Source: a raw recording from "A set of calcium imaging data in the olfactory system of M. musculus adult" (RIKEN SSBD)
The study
In vivo two-photon GCaMP imaging at several levels of the adult mouse olfactory system, comparing activity during nasal airflow (natural breathing, artificial sniffing or continuous flow) and during odors at several dilutions.

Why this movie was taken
It is one trial of a concentration series in one mouse, with octylamine, 'Pna' (probably phenethylamine) and blank trials. Here the odor is octylamine 1:900 (from the file label). The mouse is tracheotomized; artificial sniffing, one cycle per 0.6 s, is inferred. GCaMP3 reports calcium in mitral/tufted cells of the olfactory bulb, probably their dendrites in glomeruli (inferred). Both panels show the same 509 x 24 µm strip, 0.66 µm per pixel. Top: gray fluorescence, fixed contrast, lightly smoothed. Bottom: dF/F against the mean of 37-42 s, 4 µm blur: black no change, red +30%, yellow +80%, white +150% or more, blue -25%, cyan -50%. 377 frames, 0.106 s apart, each the mean of 3 scans, cover 37.0-76.9 s of a 77 s recording. Odor and sniff times are unknown. Motion, bleaching and detector offset are uncorrected. The recording was not chosen for its content and may be uneventful.

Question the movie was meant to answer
Does mitral/tufted cell fluorescence change during a trial with this odor dilution and, if so, where, when and in which direction?

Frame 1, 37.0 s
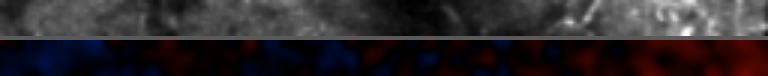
Mitral and tufted cells are the output neurons of the olfactory bulb. Each typically sends one apical dendrite into a single glomerulus, where it branches into a tuft and receives glutamate from olfactory sensory neurons expressing the same receptor. Spikes and synaptic input let calcium into these dendrites, and GCaMP3 brightens, lagging and smoothing the electrical activity. Periglomerular and granule cells inhibit mitral and tufted cells, so an odor can excite one glomerulus while suppressing its neighbours. Airflow alone can also drive the sensory neurons, partly because they are mechanosensitive, so artificial sniffing may impose a rhythm before any odor arrives. This trial asks what octylamine at 1:900 adds to that background.

The strip probably crosses several glomeruli: hazy patches of neuropil roughly 80–100 µm wide, the size of mouse glomeruli, are separated by a dim gap that may be a vessel or poorly labelled tissue. Thin bright processes, probably dendrites, lie beside the brightest patch. The cells appear near rest. That brightest patch is modestly above its 37–42 s average and the patch at the opposite end slightly below, which could reflect sniff-phase activity, slow drift or tissue motion. Resting brightness reflects indicator level as well as calcium, so it does not rank activity.

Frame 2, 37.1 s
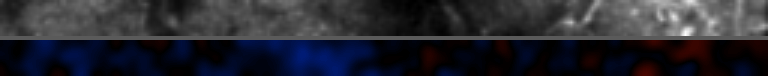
The mitral and tufted cells still look near rest, with no sign of an odor response. In a single 0.1 s step, fluorescence slips roughly 8–13% below its 37–42 s average in the neuropil bordering the dim gap, while the brightest patch loses most of its small excess and the end patch stays slightly low.

A real calcium fall is possible, for example between sniffs. GCaMP3 usually takes several hundred milliseconds to dim after activity stops, but a loss of this size needs only the first part of that decay, so its speed does not rule calcium out. The tissue stays within about 0.1 µm in the plane, which makes sideways slip an unlikely cause; a small shift in depth would still fit. Slow drift is a poor explanation for so brief a change. One step cannot separate inhibition, a pause in airflow drive and depth motion, and only a dip recurring about every 0.6 s would point to sniffing.

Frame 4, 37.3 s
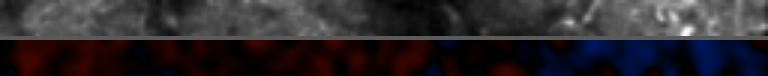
The neuropil on the two sides of the strip is now on opposite sides of rest. The patches away from the brightest one rise from slightly below their 37–42 s average to roughly 5% above it, the end patch turning first and the tissue bordering the dim gap following. The brightest patch, which fell over about 0.2 s, sits a similar amount below.

Changes this coherent over a hundred micrometres or more weaken photon noise as the explanation, and opposite signs argue against a shared change in excitation or detection. Sniff-locked glomeruli in the mouse bulb differ in their preferred phase [PMC7378796], so airflow could be driving calcium into one set of tufts as another recovers. Sideways movement is too small to matter here, but slight tissue tilt in depth could produce a similar see-saw, and only repetition near 0.6 s would favour sniffing. Nothing yet resembles an odor response.

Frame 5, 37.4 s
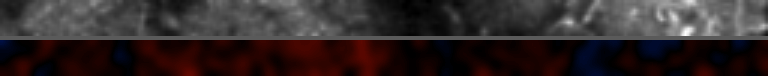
The tufts still show only small, brief fluctuations around rest, now in a new arrangement. The brightest patch recovers from roughly 5% below its 37–42 s average to near it, apart from a few low spots at its border. The patch between the end patch and the dim gap climbs to about 7–12% above, while the end patch has stopped rising, with small areas slightly below average.

The patches are therefore not a simple two-sided see-saw: the end patch turned up first and is already levelling off as its neighbour strengthens. Staggered sniff-phase activity across glomeruli could produce that order. The end patch's loss is only a few percent, close to the noise, so it says little about whether calcium or depth motion is responsible. A fine process in the brightest patch brightens without moving sideways, which argues against lateral shift there but not a change in depth. Less than one inferred sniff cycle has passed, so rhythm cannot yet be judged, and no odor response is evident.

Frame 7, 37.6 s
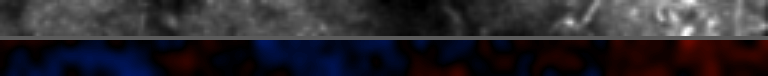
The see-saw between tufts has returned, about 0.6 s after the movie began. The brightest patch rises to roughly 5% above its 37–42 s average and holds there for two frames. The end patch slips below average first, and its neighbour follows 0.1 s later, most clearly toward the dim gap. This resembles the 37.0 s arrangement, with the brightest patch high and the end patch low, one inferred sniff cycle later. It is the first hint of recurrence, but one repeat is weak evidence.

If calcium is responsible, airflow is probably driving glomeruli at different sniff phases. The neighbouring patch swings from about 10% above to 5% below in 0.2 s, which is brisk for GCaMP3 but small in size. Rhythmic depth shifts, from the airflow pump or the mouse's own breathing, could still produce the same rhythm. Swings this small that reverse this fast are not an odor response.

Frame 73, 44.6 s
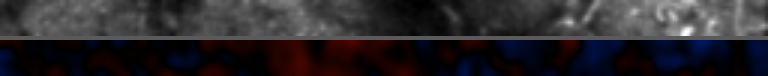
Over about twelve cycles the mitral and tufted cell tufts keep oscillating around rest, and no glomerulus has moved to a new level. The period is 0.60 s, matching the inferred sniff, and each patch keeps its own phase: the end patch peaks about 0.06 s before the tissue beside the dim gap, and the brightest patch about 0.18 s after it. The patches are thus staggered by up to a third of a cycle or more rather than exactly reversed.

The phase is uniform within a patch and jumps at patch borders, as expected if each glomerulus responds to airflow with its own latency. Artificial sniffing and unpatterned airflow are known to drive sensory axons in about half of glomeruli [PMC13116878]. The blank trial shows the same rhythm and the same order, so it needs no odor. In-plane movement at this rhythm is only about 0.05 µm, too small to explain swings of roughly 5–15%; a depth component cannot be excluded. Lows slightly outweigh highs, perhaps from bleaching or slow adaptation. Either octylamine has not arrived, or its effect here is within this rhythm.

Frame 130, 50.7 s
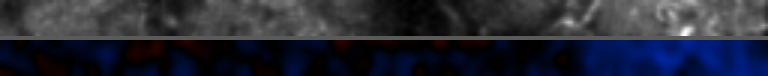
The mitral and tufted cell tufts in the brightest patch have slid to a lower level. As late as about 47 s this patch still rose above its 37–42 s average within a cycle. From about 48 s it sank over some 3 s, and now it stays below throughout, from roughly 6% to 19% low. The tissue beside the dim gap has also slipped by about 5–10% on average, while the end patch stays near rest. The 0.60 s rhythm persists in the same order, riding on the reduced baseline.

The loss is greatest inside one probable glomerulus, stopping near the branched process, so weaker airflow drive or local inhibition could contribute. It is not convincing as an octylamine response: it is gradual, and the same patch sinks more slightly, by about 5–7%, in the blank trial and at octylamine 1:300. Bleaching, adaptation to repeated sniffs or slow depth drift could all produce such a slide; sideways drift is under 0.2 µm. Nothing so far marks the arrival of odor.

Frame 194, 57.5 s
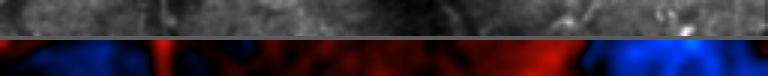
Odor has probably reached the nose. At about 55.2–55.3 s, within 0.3–0.4 s, the mitral and tufted cells beside the dim gap jump from slightly below their 37–42 s average to a swinging level averaging roughly 25–40% above it, easing since. Tissue between the gap and the branched process rises to about 15% above over the next second. This step occurs at the same moment in trials with octylamine 1:300 and with the other amine, but not in the blank, so it is an odor response, with each sniff still adding a pulse.

A thin process between the end patch and its neighbour lights up at that same step, as it does in the other odor trials. It is therefore probably a dendrite filling with calcium rather than tissue coming into focus.

The brightest patch sinks further, to roughly 20–25% low, and almost stops following the rhythm; the end patch is slightly low. The blank trial shows a dip of similar size in the brightest patch at this time, though its rhythm survives better there. The dip itself may therefore reflect a change in airflow when the valve switches, while octylamine-driven inhibition could add the loss of rhythm.

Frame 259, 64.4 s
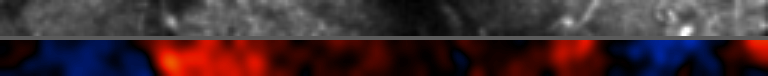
As the first odor response fades, a second glomerulus begins to fire. The neighbouring patch contains two units. Its gap-side portion decays from its earlier rise back to the 37–42 s average, still swinging by about 8% each way with the sniffs. The portion beside the end patch, about 75 µm wide, stayed at baseline until about 61–61.5 s and has since climbed gradually to roughly 20–25% above, higher in one bright spot.

The same unit climbs in the octylamine 1:300 trial, about 1.5–2 s earlier, but not at this time in the blank or 1:900 'Pna' trial. This makes octylamine the probable cause and focus drift a poor one. The climb starts some 6 s after the first response, so it may depend on slow build-up of this amine in the nasal mucus, or on recruitment through bulb circuits; the movie cannot say which.

At about 62 s the brightest patch recovers close to its average and follows the rhythm again. It does so in the blank too, so this probably marks the airflow or valve switching back. Tissue beyond it rises by about 15% from 60–61 s, and that rise is missing in the blank. The end patch stays about 5–10% low.

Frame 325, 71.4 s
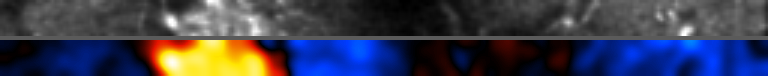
Mitral and tufted cells in one glomerulus are now strongly excited, and the airflow drive to its neighbours has apparently been cut. The unit beside the end patch, about 75–85 µm wide, climbed to roughly 50% above its 37–42 s average by 66.5 s, wavered there, and has stepped up again since about 70.1 s to average roughly 80%, with spots above 130%. Bright spots and strands stand out as individual dendrites or cells. A response this strong in the same unit appears in the other octylamine trial but not in the blank, so most of it is probably due to octylamine.

At about 70.1–70.7 s the 0.60 s rhythm almost vanishes. The gap-side tissue drops to about 20% low and the brightest patch to nearly 20%. The same arrest and the same two drops occur at this moment in the blank, so neither octylamine nor inhibition from the excited unit is needed to explain them. The sniffing airflow probably stopped or became continuous, removing the pulses that had kept these tufts above their unstimulated level. That change may also have helped drive the unit's second step, because the unit rises after 70 s in the 'Pna' trials as well.

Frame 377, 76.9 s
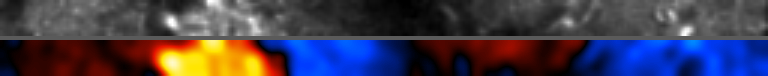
The strongly excited unit peaked near 73 s and is now slowly declining, so its mitral and tufted cells are probably still receiving sustained drive but adapting. Its average falls from about 90–95% to roughly 70% above the 37–42 s average, a loss of about a quarter, while the same bright strands remain. The gap-side tissue and the brightest patch stay about 20–25% low, as lost airflow drive would predict.

The end patch crossed from slightly low to about 10% above between 71.5 and 74.7 s, and has eased a little within the last cycle. Tissue between the gap and the branched process has risen by a similar amount. Both also rise during these seconds in the blank trial, so they follow the change in airflow rather than octylamine; slow rebound or a response to steady flow are possible.

The rhythm remains nearly absent, and the movie ends without recovery. In the blank, the excited unit's position gains only about 10% by this time, so most of its signal here is probably an octylamine response that has outlasted the first one by about ten seconds. Tissue has moved by only about half a micrometre in the plane, and focus drift is unlikely to repeat at the same moments across trials.

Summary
Mitral and tufted cells send apical dendrites into glomeruli, where sensory neurons excite them and local interneurons inhibit them; GCaMP3 reports the resulting calcium slowly. From 37 to 55 s the tufts oscillated with a 0.60 s period, each patch at its own phase, while the brightest patch slid about 10–15% low after 48 s. At 55.2–55.3 s the tissue beside the dim gap jumped to average roughly 25–40% above its 37–42 s average, a thin process lit up, and tissue beyond the gap rose about 15%; these faded over the next 6–10 s. The brightest patch fell to 20–25% low and recovered near 62 s. The unit beside the end patch left baseline at about 61–61.5 s, reached about 50% by 66.5 s, stepped up again from 70.1 s, peaked near 73 s at 90–95% and eased to about 70%. At 70.1 s the rhythm stopped, and the gap-side tissue and brightest patch fell to about 20% low.

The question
Yes, fluorescence changes, in both directions and by region, and other trials from this series help to assign causes. The 55.2 s rise beside the gap occurs in the other odor trials examined and not in the blank, so it probably marks odor arrival. The gradual rise of the 75–85 µm unit from 61–61.5 s appears with both octylamine dilutions, earlier at 1:300, and is absent at that time from the blank and the 'Pna' 1:900 trial. The dimming of the brightest patch at 55 s, and the loss of rhythm with falls in two patches at 70.1 s, also occur in the blank, so they mainly follow airflow rather than octylamine. Stimulus times are inferred from these shared steps. In-plane drift is about half a micrometre, and depth drift is unlikely to repeat at the same moments in each trial. With single trials per condition, response size is uncertain.

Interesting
First, octylamine produced a fast response and a slow one in adjoining units, about 6 s apart. The slow one began as the first faded and came 1.5–2 s earlier at 1:300. Slow build-up of the amine in mucus or recruitment through bulb circuits could explain it. I am confident of the timing, less of the cause; imaging sensory axon terminals in the same glomeruli would separate these.

Second, the largest dimming was not odor inhibition. The gap-side tissue and brightest patch fell at 70.1 s in all the trials examined where they were not held up by odor or already low, including the blank, when the sniff rhythm stopped. Their baseline during sniffing therefore probably includes airflow-driven calcium, in line with airflow-driven sensory input in about half of glomeruli [PMC13116878]. I am fairly confident; an airflow record would confirm it.

Third, the glomerulus-sized patches kept fixed, different phases of the 0.60 s rhythm, the end patch leading and the brightest lagging, in every trial examined. Different latencies to airflow are the likeliest reason, since phase changes at patch borders and in-plane motion is only about 0.05 µm. I have moderate to high confidence; a calcium-insensitive fluorophore would exclude depth motion.

